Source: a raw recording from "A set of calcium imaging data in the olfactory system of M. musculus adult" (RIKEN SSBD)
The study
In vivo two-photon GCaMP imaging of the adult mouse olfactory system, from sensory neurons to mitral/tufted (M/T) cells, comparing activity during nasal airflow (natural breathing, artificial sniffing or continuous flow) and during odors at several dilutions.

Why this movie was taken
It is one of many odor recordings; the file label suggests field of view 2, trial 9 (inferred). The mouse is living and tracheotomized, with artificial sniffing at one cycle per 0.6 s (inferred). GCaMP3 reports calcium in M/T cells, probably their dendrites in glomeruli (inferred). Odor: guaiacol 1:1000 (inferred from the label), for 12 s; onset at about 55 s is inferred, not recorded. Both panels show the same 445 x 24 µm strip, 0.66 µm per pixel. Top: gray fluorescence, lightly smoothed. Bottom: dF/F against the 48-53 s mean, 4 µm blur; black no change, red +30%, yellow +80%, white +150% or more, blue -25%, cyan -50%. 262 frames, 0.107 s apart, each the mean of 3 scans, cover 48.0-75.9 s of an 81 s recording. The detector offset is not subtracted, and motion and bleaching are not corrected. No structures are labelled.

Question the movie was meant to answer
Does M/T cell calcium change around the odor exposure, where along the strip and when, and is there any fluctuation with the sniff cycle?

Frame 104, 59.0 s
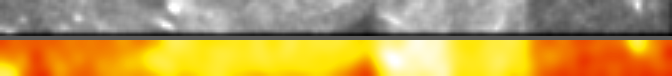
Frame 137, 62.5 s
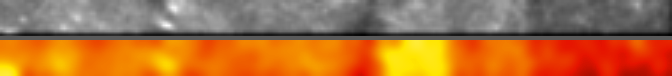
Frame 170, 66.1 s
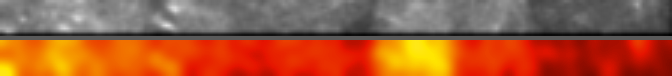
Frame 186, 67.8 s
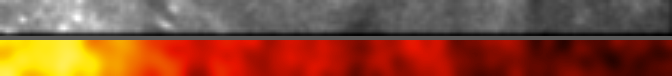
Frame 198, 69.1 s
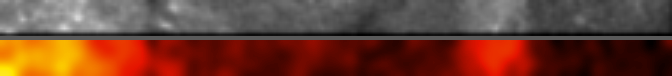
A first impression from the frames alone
Neighboring territories move from near-synchrony before odor to nearly opposite sniff phase after it. Frames and earlier measurements: pulses mostly coincide before odor, trail the middle by about 0.15-0.19 s during odor, and after odor small peaks at this end fall at the middle's troughs (for example 75.0-75.1 and 75.7 s). The relation persists to the end of the movie. Known: mitral and tufted cells lock to different sniff phases, and odor advances mitral firing. Inference: the end may be inhibited early in each sniff by the middle, or change from airflow-driven to late odor-driven input. A rolling sum of a decaying signal and a small pulse could bias peak times.

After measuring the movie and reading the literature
Neighboring smell-circuit patches flip to opposite sniff timing
Two neighboring patches of one mouse's olfactory bulb pulse together with each sniff before a 12-second odor and in opposite time for about three seconds after it, in four of four recordings, but the cause is untested.

What causes this could not be tested: there is no sniff trace, no recording of sensory terminals, no change of sniff rate and no silencing. The count is four recordings from one mouse, one field and one odor.

During artificial sniffing of clean air the strip pulses together at 1.666 Hz. The left end peaks 10-20 degrees before the middle, and no cycle of 44 is opposite. Guaiacol breaks this unity. The middle advances by about 50 degrees while the end slips later, so that they are about 100 degrees apart early in the odor and 118-147 degrees apart late; 30 of 32 late-odor cycles have opposite sign. In the first 3.3 seconds analysed after odor the end is at 180-201 degrees in 4 of 4 trials, and over the full post-odor window 33 of 40 cycles are opposite. Each recording starts in phase, so the state presumably resets between trials.

The reader's claim that the relation lasts to the end of the movie must be narrowed. In the second half of the post-odor period it is clear in one trial, weak in two and absent in one. The late-odor lag is larger than stated, and single post-odor peaks barely exceed trend residue at other frequencies.

Processing is an unlikely source. Averaging three scans treats both regions alike; trend order, frame differences and every-other-frame sampling preserve the result; measured in-plane motion predicts less than one thirtieth of the signal; the dim half of the end shows the same phase; and G2 stays at +0.9 correlation with the middle. Depth motion and aliasing of faster rhythms remain untested.

Cause is undecided. A large quarter-cycle delayed component appears with the odor, and the end outlasts the odor, which suits late or slow excitation. Such input dynamics are known. The sign-inverted remainder suits inhibition. At odor offset the end stays high while the middle and G2 fall, but in three of four trials it was already rising one cycle earlier, in trial 6 it rose no further, and it later fell while the middle's mean stayed low. These count against simple release from inhibition by the middle.

The nearest paper opened, PMC7378796, shows odor advancing mitral sniff phase. What may be new is a delayed territory ending opposite to its neighbor for seconds after odor. The likely source, Iwata et al. 2017, could not be read and may already show it.

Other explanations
1. Trend, frame averaging or excerpting. Frames are means of three successive scans with the same timing for all regions, so averaging can blunt but not invert one region; trends of order 1-8, frame differences and every-other-frame sampling agree. Aliasing of a faster rhythm such as heartbeat cannot be tested without raw scans, but is unlikely to lock to the sniff in four trials. Probability 0.02.
2. Scattered or out-of-focus light: adds a positive copy and cannot invert. It may shape the intermediate zone. Probability 0.01.
3. Motion: post-odor image shift at sniff frequency is 0.072-0.086 display px (about 0.02 um) in 4 of 4 trials, somewhat more than before odor in the two trials compared; moving the static image by it predicts an amplitude of 0.0008-0.0009, against 0.032-0.059 seen. The bright spots carry a larger signal (0.044-0.067) but the dim half keeps the phase. Depth motion is not measurable. Probability 0.02.
4. Hemodynamics or detector undershoot: a fixed coupling cannot be positive before and negative after odor. A changing one is not excluded. Probability 0.02.
5. The middle moved instead. Partly true: against the presumed fixed sniff clock M advances about 50 deg during odor and 14-20 deg after; L moves from -10 to -20 deg to 149 to 184 deg. About half the early-odor change is M's, most of the post-odor change is L's.
6. Pure late excitation (0.55 as main cause) and pure or main inhibition (0.35): not separated.

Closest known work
Nearest opened: PMC7378796 (passages). Same: odor changes the sniff phase of bulb output; putative mitral spikes advance from about 269 to 207 ms after inhalation. M's advance here (about 0.08 s) is the same kind. Differs: L is delayed, and the passages do not describe a territory opposite to its neighbor after odor. That post-odor opposition, lasting seconds, is what is left as possibly new.
PMC8059884 (passages). Same: glutamate input to M/T dendrites has varied latency, can facilitate and return slowly after odor; suppressed M/T calcium nearly always comes with suppressed glutamate. This favors an input-level cause. Differs: no opposite phase after odor in passages read.
PMC6597857 (passages). Same: inhalation-linked suppression exists (9% of mitral, 2% of superficial tufted responses), also with clean air. Differs: no odor-induced switch in passages read.
PMC3610170, PMC4672005, PMC5719977 (passages): sniff-linked dynamics, latency, adaptation; nothing matching in passages read.
Iwata 2017 not available; PMC13348895 and PMC3761593 would not open.

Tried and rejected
Rejected as causes: trend order and peak-time bias, frame subsampling, in-plane motion, by a simulated moving image, duplicate frames and saturation (main movie), light bleed (wrong sign). Undecided: pulse-versus-notch waveform and scaling with slow level. Weakened by own results: persistence to the end of the movie (1 of 4 clear) and release from inhibition at odor offset. Could not be run: raw scans, sniff pressure, sensory-input imaging, silencing, other odors or mice.

